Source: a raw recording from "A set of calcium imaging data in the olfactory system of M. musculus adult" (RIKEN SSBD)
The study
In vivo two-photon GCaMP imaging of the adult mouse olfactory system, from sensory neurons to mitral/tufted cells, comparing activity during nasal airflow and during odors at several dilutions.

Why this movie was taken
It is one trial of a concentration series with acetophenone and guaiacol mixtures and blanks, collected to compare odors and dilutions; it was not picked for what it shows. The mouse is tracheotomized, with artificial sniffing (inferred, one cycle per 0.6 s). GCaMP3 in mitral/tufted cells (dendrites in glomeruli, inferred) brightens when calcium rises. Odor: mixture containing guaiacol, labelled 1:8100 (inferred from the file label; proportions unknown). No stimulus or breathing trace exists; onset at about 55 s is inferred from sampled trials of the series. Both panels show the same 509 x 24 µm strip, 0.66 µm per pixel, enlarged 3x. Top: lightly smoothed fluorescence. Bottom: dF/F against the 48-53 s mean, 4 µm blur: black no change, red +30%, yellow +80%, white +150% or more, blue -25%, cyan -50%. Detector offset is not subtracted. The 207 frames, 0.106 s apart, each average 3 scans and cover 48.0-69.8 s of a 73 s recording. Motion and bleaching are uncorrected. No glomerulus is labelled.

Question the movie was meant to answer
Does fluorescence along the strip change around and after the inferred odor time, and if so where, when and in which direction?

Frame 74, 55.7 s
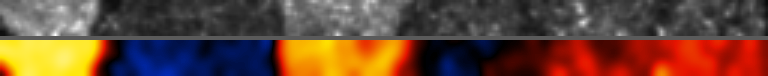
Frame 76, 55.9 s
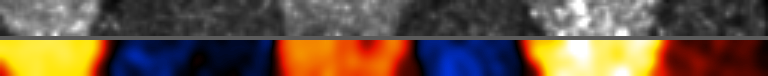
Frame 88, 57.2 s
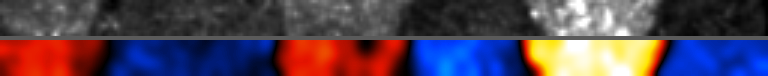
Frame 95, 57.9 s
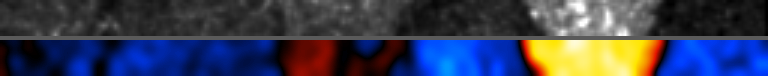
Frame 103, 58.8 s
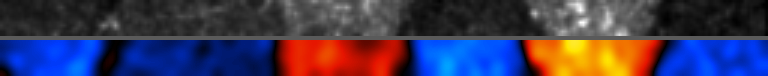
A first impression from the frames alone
One structure inside an excited glomerulus may be suppressed while the surrounding output is excited. At 55.4-55.7 s this spot rises much less than the tissue around it. It reaches about zero by 56.7 s and is below its reference from 57.3 s, while most of the surrounding region stays above. It joins the 58.8 s sniff peak only weakly and is low again at 59.1-60.4 s. The spot coincides with the brightest resting structure of the region. Static fluorescence or detector offset could shrink a positive dF/F but could not reverse its sign, and scattered light from excited neighbours would push it up. Sister mitral and tufted cells sharing one glomerulus can differ in timing and inhibition, so this may be a single strongly inhibited cell, or a process belonging to another glomerulus. The notes mention uneven input in this half but not the spot or its sign. It touches the strip edge, so slow drift out of the strip or plane is the main alternative.

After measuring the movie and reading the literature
One bright structure barely joins its glomerulus's odor response
In one mouse, a small bright structure inside an odor-excited relay station of the smell system brightened much less than the tissue around it in all four odor trials examined, but a true drop below its resting level was clear only late in one of them.

What is not shown comes first. The spot was reported to fall below its resting level. Averaged over whole sniffs with three different outlines, its raw change in this movie is between -4.9 and +1.1%, within about two baseline standard deviations. Many blue stills were sniff troughs: single frames swing from about -21% to +20%. A clear raw fall occurs in 1 of 4 odor movies, late in acetophenone 1:300 (-18 to -21%), when the whole glomerulus was already declining.

What is shown is that the spot barely joins the response of its glomerulus. At odor onset it rose 40% while surrounding tissue rose 110%; later the tissue stayed 30-40% up and the spot sat near rest. The local contrast fell in 4 of 4 odor movies (-17 to -36%) and not in the blank (+2.3%). Among bright points in this glomerulus the spot had the largest shortfall in 3 of 4 odor movies and the second largest in the other. It is not unique: two bottom-edge points also rose little in the main movie.

Could the data handling have made this? Averaging three scans and smoothing would blur the spot into its surroundings, hiding the difference rather than creating it. The display hides detector offset, but offset cancels in the local contrast. In-plane movement was at most 0.25 pixel; movement in depth was not measured, but repetition and recovery make it unlikely. The sign of the spot's own signal does depend on how much surround light is subtracted: none -2%, half -13%, all -33%. That fraction is unknown.

Ownership is inferred. The spot follows each sniff, loses more than half its light after the odor, and recovers or stays low along with its glomerulus. It leads nearby neuropil by 22-38 ms in 5 of 5 movies, but 2-8% of patches lead the glomerulus as much. In the main movie its slow local signal correlates better with the suppressed right-hand neighbour (0.70) than with its own glomerulus (0.35). Against that owner, the spot lacks the neighbour's acetophenone burst and recovers when the neighbour does not. A soma beside the tuft or a process from outside the strip remains possible.

Mixed excitation and inhibition among sister cells is known (PMC5890244), as is timing diversity with occasional suppression under artificial inhalation (PMC6597857). What remains is one further example, in one mouse, of unknown cell type. The source article was not found.

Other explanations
1. Active but not odor-driven, with no inhibition. For: raw whole-sniff changes in both guaiacol trials lie within about 5% of baseline. Against: some surround light should leak in and raise it, and acetophenone 1:300 falls about 20% late. In that trial, though, the whole glomerulus was already declining, so a faster decline of the spot could do it. About 0.4.

2. A process of the right-hand neighbour, suppressed by -46 to -65% from 56.5 s in the main movie. For: the spot-minus-neuropil lead (46-68 ms) resembles that region's (44-72 ms). Against: that region is still at -50 to -69% at 68-70 s while the spot recovers in 3 of 4 odor trials, and it bursts to about +200% at acetophenone onset while spot-minus-ring is -3 and +9%. About 0.07. A process from a glomerulus outside the strip: about 0.15.

3. Juxtaglomerular soma or tufted cell rather than mitral tuft. For: about 10 x 11 µm at half maximum in the blank. Undecidable here.

4. Drift, focus, bleaching. Against: shift 0.25 px or less, recovery, 4 of 4 odor trials, absent in the blank. About 0.03; movement in depth was not measured directly.

5. High resting brightness diluting dF/F. It shrinks the percentage but not the local absolute difference, and other bright structures rise. A bright object that displaces surrounding neuropil could still reduce that difference without inhibition; this merges with rival 1.

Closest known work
Nearest: PMC5890244 (opened in passages): sister mitral/tufted cells of the M72 glomerulus in awake mice give temporally diverse excitatory and inhibitory odor responses. Same: mixed polarity within one glomerulus. Differs: recordings from identified cells in awake mice. What is left as new here is only an imaging example within glomerular neuropil, of unknown cell type.

PMC6597857 (opened in passages): two-photon GCaMP6f with artificial inhalation; sister tufted cells differ in timing (SD of onset latency 45 ms), and inhalation-linked suppression is seen in 9% of mitral and 2% of tufted odor responses. Same: method, timing diversity, occasional suppression. Differs: identified somata, and no suppressed spot in excited neuropil in the passages read. It cites Dhawale 2010 (not opened).

PMC6175855 (opened in passages): single-glomerulus optogenetic activation; inhibited interneurons are rare, and it quotes 12% of glomerulus-connected interneurons as odor-inhibited. Differs: interneurons, optogenetic drive.

PMC3578271 (abstract only): odor coding by juxtaglomerular neurons.

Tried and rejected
Below-reference claim for the main movie: weakened; three ROIs over whole sniffs give z between -2.3 and +0.7. Sniff lead as a signature of a separate cell: weakened; 2-8% of patches lead as much, although a control in the same rows does not. Uniqueness: weakened; two bottom-edge points also rise little. Drift and focus: in-plane shift too small. Bleaching and static bright structure: rejected. Generic brightness effect: rejected as sole cause. Right-hand neighbour as owner: disfavoured. Regression on regional traces was only partly printed; the printed three-cycle correlation of spot-minus-ring was higher with the right neighbour (0.70) than with its own glomerulus (0.35) in the main movie, which goes against my reading.

